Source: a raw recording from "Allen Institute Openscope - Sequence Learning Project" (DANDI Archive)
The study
Head-fixed mice on a running wheel passively watch three 2 s natural movie clips (A, B, C) while two-photon microscopy images visual cortical areas. Random-order sessions come before and after training with fixed sequence A-B-C. The study asks whether cortical neurons come to predict a learned sequence, and whether this is common to several areas.

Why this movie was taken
One of many recordings, not chosen for its content; a random-order session with grey screens, 8 min in, after 2 recorded training sessions. Awake female mouse 677038, 109 days, Cux2-CreERT2;Camk2a-tTA;Ai93(TITL-GCaMP6f); anteromedial visual cortex (AM), 175 µm deep. GCaMP6f in upper-layer excitatory neurons brightens when a cell fires. Left: fluorescence. Right: same field as dF/F against each pixel's clip median, 0% (black) to +35% (white). Flickering speckle is noise. Single plane, 1.21 µm pixels; 4 raw frames averaged per frame (about 0.42 s), 142 frames, 0-59.26 s; smoothed; motion-corrected by the authors. Onsets (s): A 0.8, 14.8, 16.8, 18.8, 22.8, 26.8, 30.8, 36.8, 48.8, 54.8, 58.8; B -1.2, 2.8, 10.8, 34.8, 40.8, 44.8, 52.8; C 6.8, 20.8, 28.8, 38.8, 46.8; grey 4.8, 8.8, 12.8, 24.8, 32.8, 42.8, 50.8, 56.8. Running speed 0 throughout.

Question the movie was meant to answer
Which cells, if any, change fluorescence, when, and does this relate to particular clips or the grey screen?

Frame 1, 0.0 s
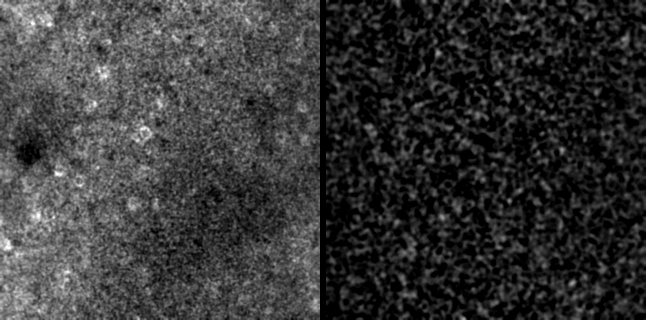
This plane cuts through upper-layer excitatory neurons of AM, a higher visual area that receives input from primary visual cortex as well as thalamic and other cortical input. When one of these cells spikes, calcium enters through voltage-gated channels and binds GCaMP6f; the indicator brightens within tens to hundreds of milliseconds and fades as calcium is cleared. In another GCaMP6f mouse line the half-decay in visual cortex is about 0.14 s (PMC4177405), so a short burst may fill only one or two of these 0.42 s frames. After two recorded training sessions, shuffled clips and grey screens test whether cells follow a particular clip, its onset or the grey screen. The mouse stays still, so running cannot explain any responses here.

Right now clip B is in its second half, and no neuron stands out as strongly active: dF/F shows only fine speckle, with no cell-sized bright body. A few somata are visible as rings because the indicator fills the cytoplasm and largely spares the nucleus. Their brightness probably reflects expression or resting calcium rather than current firing. Between them lies the diffuse glow of neuropil, the mesh of dendrites and axons, while the dark patches are probably blood vessels or their shadows. Single spikes could be hidden in the noise: in this same genotype, only about 40% were detected even in high-resolution recordings (PMC8060029).

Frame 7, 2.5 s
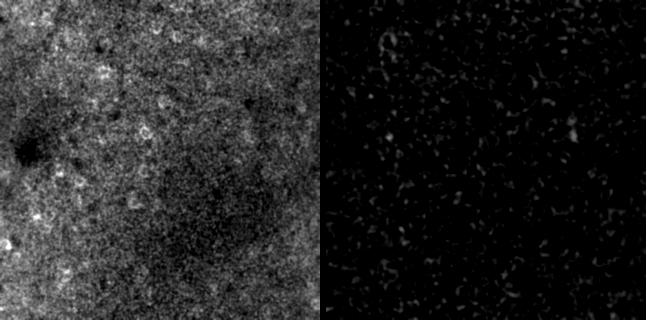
Two upper-layer neurons probably fired briefly, one after the other, while the rest of the population stayed near baseline. Late in clip B, at 0.4 s, a soma near the lateral edge of the field, on the side away from the large dark vessel, brightens in both fluorescence and dF/F, then is lost in the speckle by 0.8 s. A single averaged frame fits a few spikes, but is weak evidence.

The second case is stronger. A soma near the corner above the vessel brightens at 0.8 s, is dimmer at 1.3 s and gone by 1.7 s, the fast rise and slower fall expected as calcium enters and is then cleared. Its rise coincides with the B-to-A switch, so it could be answering A's onset, the end of B, or neither; repeats of A must decide.

At 2.5 s a small spot and a faint ring appear, too weak to call. The diffuse signal also falls across the field, mostly by 0.4 s. It falls at least as much in tissue shadowed by a vessel as in bright tissue, whereas neuropil calcium should change less there, so stray screen light reaching the detector is likelier than quieter neuropil.

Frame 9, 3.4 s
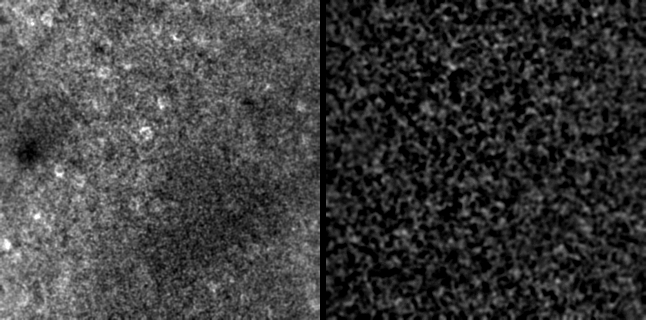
Diffuse signal rises across almost the whole field just after the A-to-B switch at 2.8 s, while individual somata stay mostly quiet. dF/F is low at 2.5 s, begins to recover at 2.9 s and is raised nearly everywhere by 3.4 s. Dendrites and axons sharing input evoked by the new clip would brighten most where GCaMP6f fluorescence is strong. Instead the rise is at least as large in tissue shadowed by a vessel as in bright tissue, so most of it is probably stray light from a brighter screen reaching the detector. A smaller neuropil response could be hidden beneath it. Later onsets must show whether the rise recurs.

The soma near the edge farthest from the large vessel probably fired again. It brightens in both fluorescence and dF/F at 2.9 s, then is lost in the raised background at 3.4 s. It sits exactly where a soma flared at 0.4 s, so it is almost certainly the same neuron. It has now fired late in one B and at the onset of the next, which does not suggest a fixed phase. The small spot seen at 2.5 s is gone by 2.9 s, so it remains uninterpretable.

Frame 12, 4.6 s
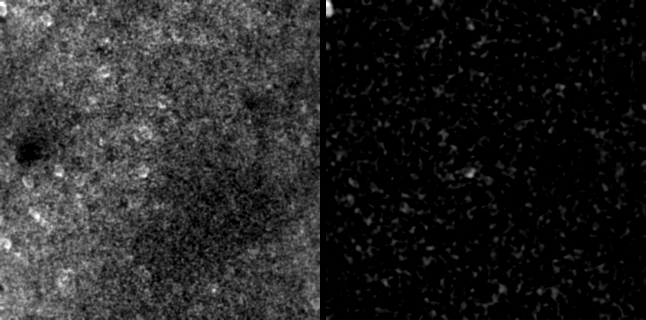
Three upper-layer neurons fired one after another in the second half of clip B, before the grey screen at 4.8 s. A soma just below the large vessel brightens at 3.8 s and is lost by 4.2 s; it is clear but lasts one frame. At 4.2 s a soma near the middle of the field flares strongly in both fluorescence and dF/F and is much dimmer at 4.6 s, consistent with a brief burst. A soma cut off by the field's edge at the corner above the vessel also brightens at 4.2 s but stays bright at 4.6 s, suggesting longer firing.

The corner soma is not the one active at 0.8 s: it lies about 50 µm away. The earlier cell stays at baseline here, so its link to A's onset is still untested. For all three neurons now active, late-B drive and spontaneous firing both fit.

Diffuse signal collapses field-wide at 4.6 s, as at 2.5 s. Both dips come late in a clip, and this one is as large in vessel-shadowed tissue as in bright tissue. A darker screen sending less stray light to the detector therefore fits better than quietening neuropil.

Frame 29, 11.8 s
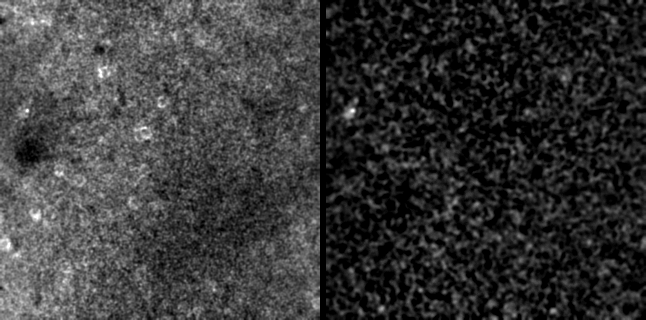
Different upper-layer neurons fire briefly in turn, the strongest just as clip C gives way to grey at 8.8 s. The two somata active at 4.6 s are silent by 5.9 s, and none stands out clearly in mid-grey or early C. At 8.0 s, 1.2 s into C, a soma well below the vessel saturates dF/F for one frame; at 8.4 s a compact one between the vessel and the centre flares and lasts into 8.8 s. A soma above the centre is already bright at 8.8 s, strongest at 9.2 s and fading at 9.7 s, probably a multi-spike burst. It could be signalling the end of C or grey onset, or firing spontaneously. The soma below the vessel that fired at 3.8 s in B is also weakly active at 8.8 s, so it is not tied to B.

Late in grey, at 10.5 s, a soma below the vessel fires. Early in B, a soma near the corner farthest from the vessel flares at 11.3 s and one just above the vessel at 11.8 s. No cell has yet repeated convincingly with a clip.

Diffuse signal is low late in C but had already recovered in grey by 5.9 s, before C began. A new clip is not required for the rise; changing screen brightness could produce both.

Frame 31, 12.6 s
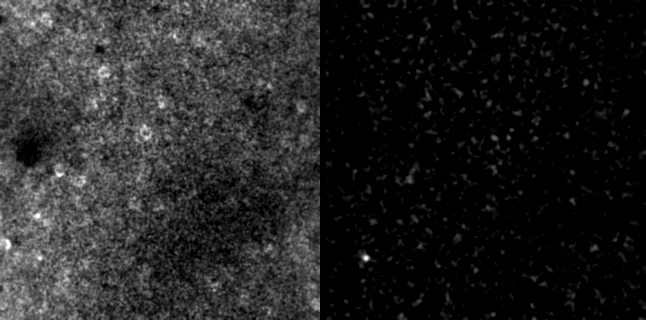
Clip B does not re-recruit its earlier neurons: the central and corner somata that fired 1.4 s into the previous B stay near baseline at the matching moment, 12.2 s. One repeat cannot exclude unreliable drive, but it favours spontaneous or variable firing over a fixed response to late B. Instead, the soma just above the vessel is silent by 12.2 s, when a small soma beside the dark patch on the far side of the field is brightest in both fluorescence and dF/F. That cell had already brightened at 11.3 s, so it fired intermittently through B; it is gone by 12.6 s, when a compact spot well below the vessel appears, perhaps a soma clipped by the plane. The spot rests on a single frame, fitting a few spikes at most.

Diffuse signal falls partly at 12.2 s and collapses by 12.6 s, just before grey, as it did late in the first B and in A and C. The fall is at least as large in vessel-shadowed tissue as in bright tissue, so it probably follows a darkening screen rather than quietening neuropil.

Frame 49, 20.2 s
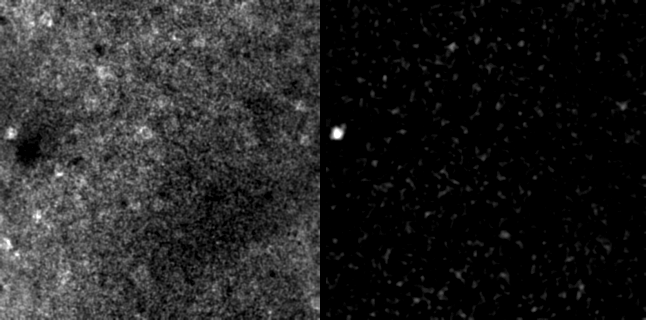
Three consecutive showings of clip A recruit different upper-layer neurons, so no strong fixed response to A emerges. Grey is not silent before them: the soma near the edge farthest from the vessel saturates dF/F at 13.0 s, just after B ends, and a soma near the far lower corner fires at 14.3–14.7 s. The far-edge soma is in the position active at 0.4 and 2.9 s, and it brightens again at 16.0–16.4 s, late in the first A. This one neuron thus fires in B, grey and A.

At 17.7 s, midway through the second A, a soma below the vessel flares, with a weaker neighbour; the neighbour then peaks at 18.5 s, and both are lost by 18.9 s. In the third A a soma beside the vessel rises at 19.8 s and saturates dF/F at 20.2 s, probably a multi-spike burst, yet it was quiet in the first two.

Diffuse signal is high in grey and near A's onset, but low at 16.4 and 20.2 s. The late-clip dip therefore recurs even when A follows A, so it does not require an upcoming grey screen or a change of clip. It is as large in vessel-shadowed as in bright tissue, which points to stray screen light.

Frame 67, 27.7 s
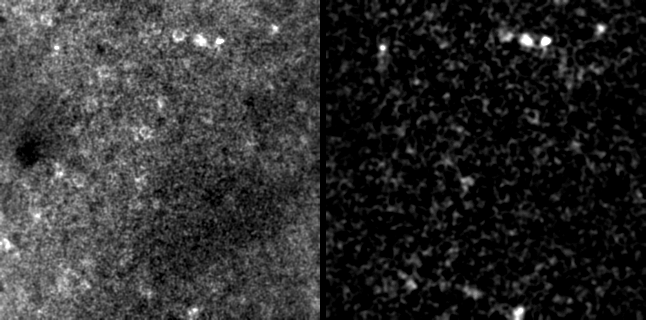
Several upper-layer neurons fire together for the first time, starting about 0.5 s into the A that follows grey. At 27.3 s a central soma, one near the upper corner away from the vessel and two members of a row far above the centre are already bright. At 27.7 s the row of three neighbouring somata is at its strongest, two saturating dF/F, with others in both upper corners and at the bottom edge. Somatic rings keep their positions, so firing fits better than a plane shift. Shared input probably recruited this group, whether from A, grey offset or an internal event.

The row stayed dark in the previous A, when an edge soma below the vessel instead saturated dF/F at 24.0 s and faded by 25.2 s. It was also dark after the earlier grey-to-A switch at 14.8 s, so neither A nor A after grey is a reliable trigger. The upper-corner soma was already weakly bright early in grey, and the far-edge soma fired at 25.6 s, also in grey.

Diffuse signal recovers early in C and dips by 22.7 s, but falls only mildly through grey to 26.5 s. Grey has constant luminance, so this fits stray screen light better than a 2 s rhythm or clip-evoked neuropil.

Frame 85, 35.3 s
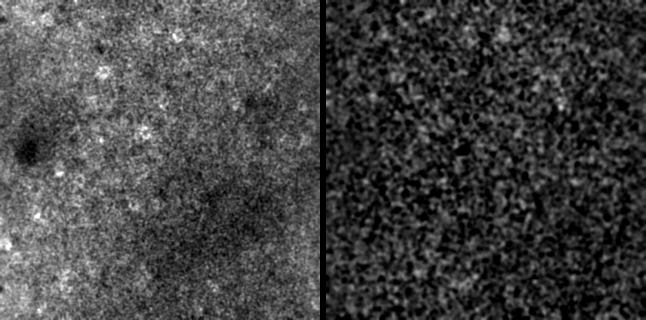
The group that fired after grey was not re-recruited by the next A: its row of somata was nearly faded at 29.0 s, gone by 30.3 s, and still dark at 31.5 s, 0.7 s into A following C. A alone is therefore not a reliable trigger, though context or variable firing could explain the difference.

Other neurons fire in turn instead. A soma below the far-side dark patch saturates dF/F at 29.0–29.4 s, early in C. One below the vessel flares at 30.7, 31.5 and 32.4 s, from about A's onset through A. It is the same soma that fired 0.9 s into A at 17.7 s, the first neuron seen to repeat at a similar phase of one clip, although it stayed silent in three showings of A between. The upper-corner soma on the vessel side fires at 32.8 s, as A gives way to grey; it also fired at 27.3–28.2 s at a different phase, so it shows no stimulus locking.

Diffuse signal is lowest late in the first A, at 28.6 s, and nearly as low at 31.5 s, early in the next, so low values are not confined to clip ends. It rises through grey and is raised field-wide 0.5 s into B, as at 3.4 and 11.3 s. Screen-driven light remains the simplest account. No soma fires strongly now; one at or beside the row is faintly brighter.

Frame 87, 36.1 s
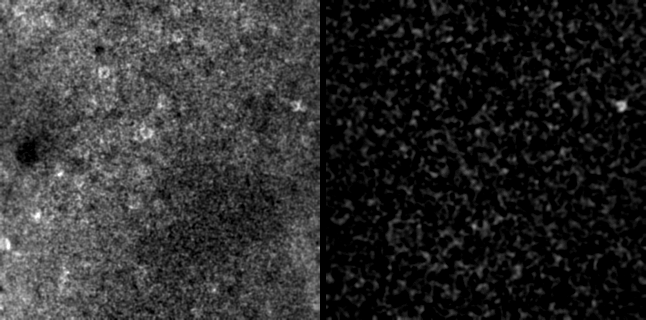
One upper-layer neuron probably fires a brief burst late in clip B as the diffuse signal falls around it. At 36.1 s, 1.3 s into B, the soma between the far-side dark patch and the nearby edge brightens in both fluorescence and dF/F, having not stood out at 35.7 s. It is the far-edge cell that fired 1.6 s into B at 0.4 s, so a phase-matched repeat exists. It is not the small soma active at 12.2 s, which lies nearly 80 µm away. However, the same cell has also fired in grey, at 13.0 and 25.6 s, and late in A, at 16.0 s, and it was quiet late in two intervening Bs. Frequent spontaneous or broadly tuned firing therefore fits better than a B response. The faint soma at or beside the row is lost by 35.7 s, too brief to interpret.

Diffuse signal drops partly at 35.7 s and further by 36.1 s. Early rise then later fall has now appeared in every full B, at similar phase, which points to the clip itself. Somatic rings keep their positions, which argues against a large focus loss, and a screen brightening and dimming would suffice.

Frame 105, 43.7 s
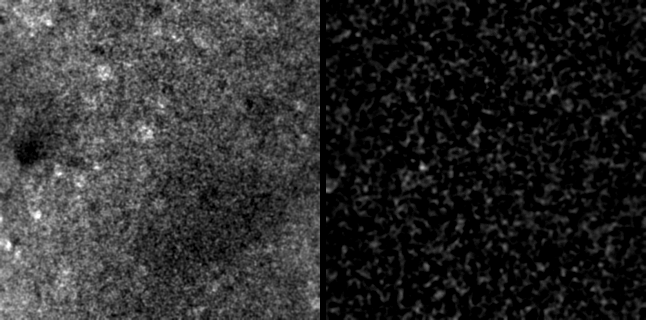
Upper-layer neurons keep firing in turn, and one of them repeats in clip C. The far-edge soma's burst lasts through 36.6 s and is gone by 37.4 s; it stays dark at 42.4 s, 1.6 s into the next B, so late B does not reliably drive it. During A, at 38.2 s, one of the persistently visible ring somata brightens for about one frame.

At 39.5–39.9 s, 0.7–1.1 s into C, the soma just below the far-side dark patch saturates dF/F, probably a multi-spike burst, and is gone by 40.3 s. It is the same cell that fired early in the previous C, at 29.0–29.4 s, and it was silent in between. That makes it a candidate for a C response, although the Cs at 6.8 and 20.8 s did not drive it. The upper-corner soma on the vessel side fires at 40.3–41.2 s, across the switch from C to B. At 42.4 s a compact spot at the edge below the vessel saturates, leaving only a faint glow by 43.7 s, in grey, when a weak spot nearer the centre appears.

Diffuse signal stays mostly low through A. It then peaks separately early in C and early in B, falling between them, so the B rise does not begin in C. Each rise is at least as large in vessel-shadowed as in bright tissue, as stray screen light would be.

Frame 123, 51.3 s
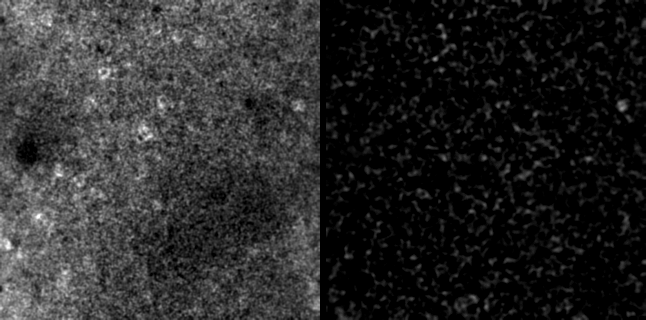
The far-edge soma between the dark patch and the nearby edge is not selective for B. It brightens only weakly 1.4 s into B, at 46.2 s, then fires at 49.2 s and saturates dF/F at 50.0 s, 1.2 s into A, and still glows at 51.3 s, in grey. That lingering signal suggests a multi-spike burst or continued firing. Its activity crosses clips and grey, so broad tuning or spontaneous firing fits better than a B response.

Another neuron gains support for A: the soma below the vessel fires at 49.6 s, 0.8 s into A, much as at 17.7 and 31.5 s, yet most showings of A leave it silent.

Others fire singly. A soma between the vessel and the centre saturates dF/F at 44.6 s, still in grey, and is fading at 45.0 s as B begins. A compact soma near the bottom edge glows early in B, saturates at 47.1 s, 0.3 s into C, and is lost by 48.8 s. The upper-corner soma on the vessel side is active at 45.4–45.8 s. The C candidate below the dark patch brightens only faintly at 47.5–48.3 s.

Diffuse signal rises by 45.4 s, early in B, is already falling at 46.2 s and collapses by 46.7 s. The early-rise, late-fall pattern of B therefore holds, equally in shadowed and bright tissue, as expected of light from the screen.

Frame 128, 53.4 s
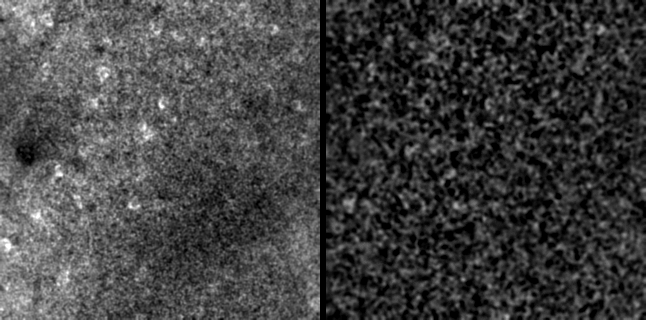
Upper-layer somata stay mostly quiet through grey and into clip B, while the diffuse signal jumps field-wide only after B begins. The soma between the far-side dark patch and the nearby edge is lost in the speckle by 51.7 s, as expected when calcium is cleared after firing stops. A hint there at 52.5 s is too weak to call renewed firing. No cell clearly marks grey onset or its end.

Diffuse signal climbs gradually through grey to 52.5 s, dips at 53.0 s and jumps at 53.4 s, 0.6 s into B. Every full B so far, at 3.4, 11.3, 35.3, 41.6 and 45.4 s, has risen at this phase, so the rise is tied to the clip. It is of similar size in vessel-shadowed and bright tissue, so screen light reaching the detector probably supplies most of it; the slightly larger rise in bright tissue leaves room for some B-evoked neuropil input.

At 53.4 s the somatic rings keep their positions and overall pattern, so a plane shift is unlikely. The upper-corner soma away from the vessel that fired at 27.3 s brightens modestly and probably fired a few spikes; other faint brightening is not secure.

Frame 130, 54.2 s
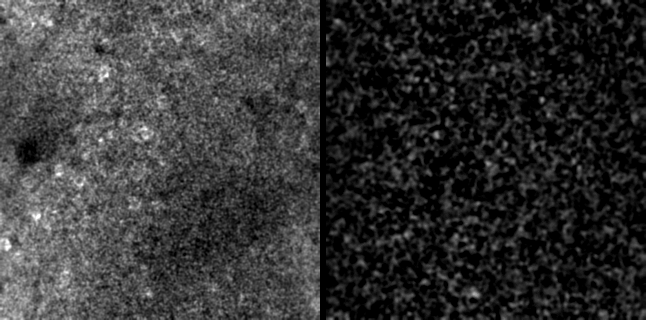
Upper-layer activity stays sparse as clip B runs on: one neuron probably fires a few spikes while the diffuse signal falls. At 54.2 s, 1.4 s into B, the compact soma near the bottom edge brightens modestly in both fluorescence and dF/F, having not stood out at 53.8 s. It occupies the same position as the soma that glowed in B at 45.4 s and saturated early in C at 47.1 s, so one neuron is active in both clips. The cell between the far-side dark patch and the nearby edge shows no clear dF/F rise at this matching phase, further weakening a fixed late-B response.

The field-wide rise at 53.4 s has already dropped by 53.8 s and is lower still at 54.2 s, so the early rise and later fall seen in every full B recurs. The somatic pattern barely moves over these frames, which argues against a lateral shift or large focus change; a dimming screen is the likelier cause.

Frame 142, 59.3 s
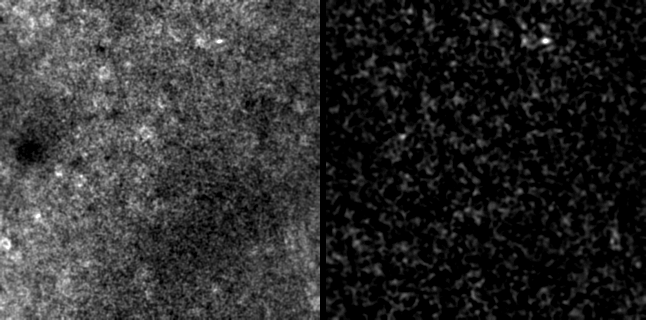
Upper-layer neurons fire strongly during grey, so a moving clip is not needed to drive them. Before that, at 54.6 s, 1.8 s into B, the central soma saturates dF/F for one frame. It is the cell that fired 1.4 s into B at 4.2 s; its two strongest events thus fall late in B, but the four full Bs between left it silent, so any drive is unreliable. The compact soma near the bottom edge is bright at 55.1–55.5 s, in A, and again at 56.7 and 57.6 s. Its activity spans B, C, A and grey, which argues against clip selectivity. The far-edge soma fires once more late in A, at 56.3 s.

In grey, a soma below the vessel saturates dF/F at 57.6 s, is near baseline at 58.0 s and saturates again at 58.4–58.8 s, fitting two bursts. Another toward the far lower side flares at 58.0 s, and an edge soma beside the vessel and an upper-corner one at 58.4 s. All are near baseline by 59.3 s.

At 59.3 s, 0.5 s into A after grey, two somata brighten at the positions of two row members first bright 0.5 s into A at 27.3 s, so they are almost certainly the same cells. This revives a possible grey-to-A response, but none followed the 14.8 s onset.

Diffuse signal bottoms late in A, rises in grey and falls early in A, so clip onset does not simply raise it.

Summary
Upper-layer excitatory neurons in AM fire sparsely. Spikes let calcium in, GCaMP6f brightens, and the signal fades as calcium is cleared. Mostly single somata flared for one or two frames: a central soma at 4.2 s and again at 54.6 s, both late in B; one above centre at 8.8–9.7 s, as C gave way to grey; one beside the vessel at 20.2 s in A; one below the far-side dark patch at 29.0–29.4 and 39.5–39.9 s, both early in C. The far-edge soma fired repeatedly in A, B and grey. The clearest group event began at 27.3 s, 0.5 s into A after grey, when neighbouring row somata and several distant ones brightened together. At 57.6–58.8 s, others fired in grey. At 59.3 s two row members brightened again. Diffuse signal rose and fell with the clips, but about equally in vessel-shadowed and bright tissue, so it is probably mostly stray screen light. The mouse never ran, so running explains none of this.

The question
Partly answered. Individual neurons clearly changed fluorescence during clips and grey, so no moving clip was required. No cell was reliably selective for A, B, C or grey. The best clip candidate is the soma below the far-side dark patch: two strong responses and one faint (47.5 s) in five showings of C, and almost nothing elsewhere. The central soma fired strongly in two of six full Bs, and one below the vessel in three of ten As followed for at least 1 s, though its activity at 30.7 s began around or before A's onset. With 32 cells compared against shuffled clip labels, none is secure after allowing for the number tested. Two row members fired early in A after grey at 27.3 and 59.3 s, but not after the switch at 14.8 s or in A at 22.8 or 30.8 s, and the movie ends 0.5 s into the last A. Learned prediction cannot be judged from this random-order clip.

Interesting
1. Neighbouring row somata fired together at 27.3–28.2 s, and two brightened again at 59.3 s. They may share input or be connected. Co-activity and recurrence are clear, their cause unknown. Compare their trial-by-trial correlations with distance-matched pairs across the session, and separate A after grey from other transitions.

2. Diffuse signal rose early and fell late in all six full Bs, stayed mostly low in A and was steadier in grey. The same mouse showed nearly the same clip profiles in two sessions on other days; another mouse showed much smaller swings that scaled with tissue brightness. Stray screen light is the best explanation here, with a smaller neuropil part possible. Subtract the signal in vessel-shadowed tissue before measuring neuropil, and compare it with screen luminance.

3. The far-edge soma fired at 0.4 s in B, 13.0 and 25.6 s in grey, 16.0 s in A, 36.1 s in B and 50.0 and 56.3 s in A. It is one cell; broad tuning or spontaneous firing is a guess. Extract its trace, infer spikes and compare repeats with shuffled stimulus times.

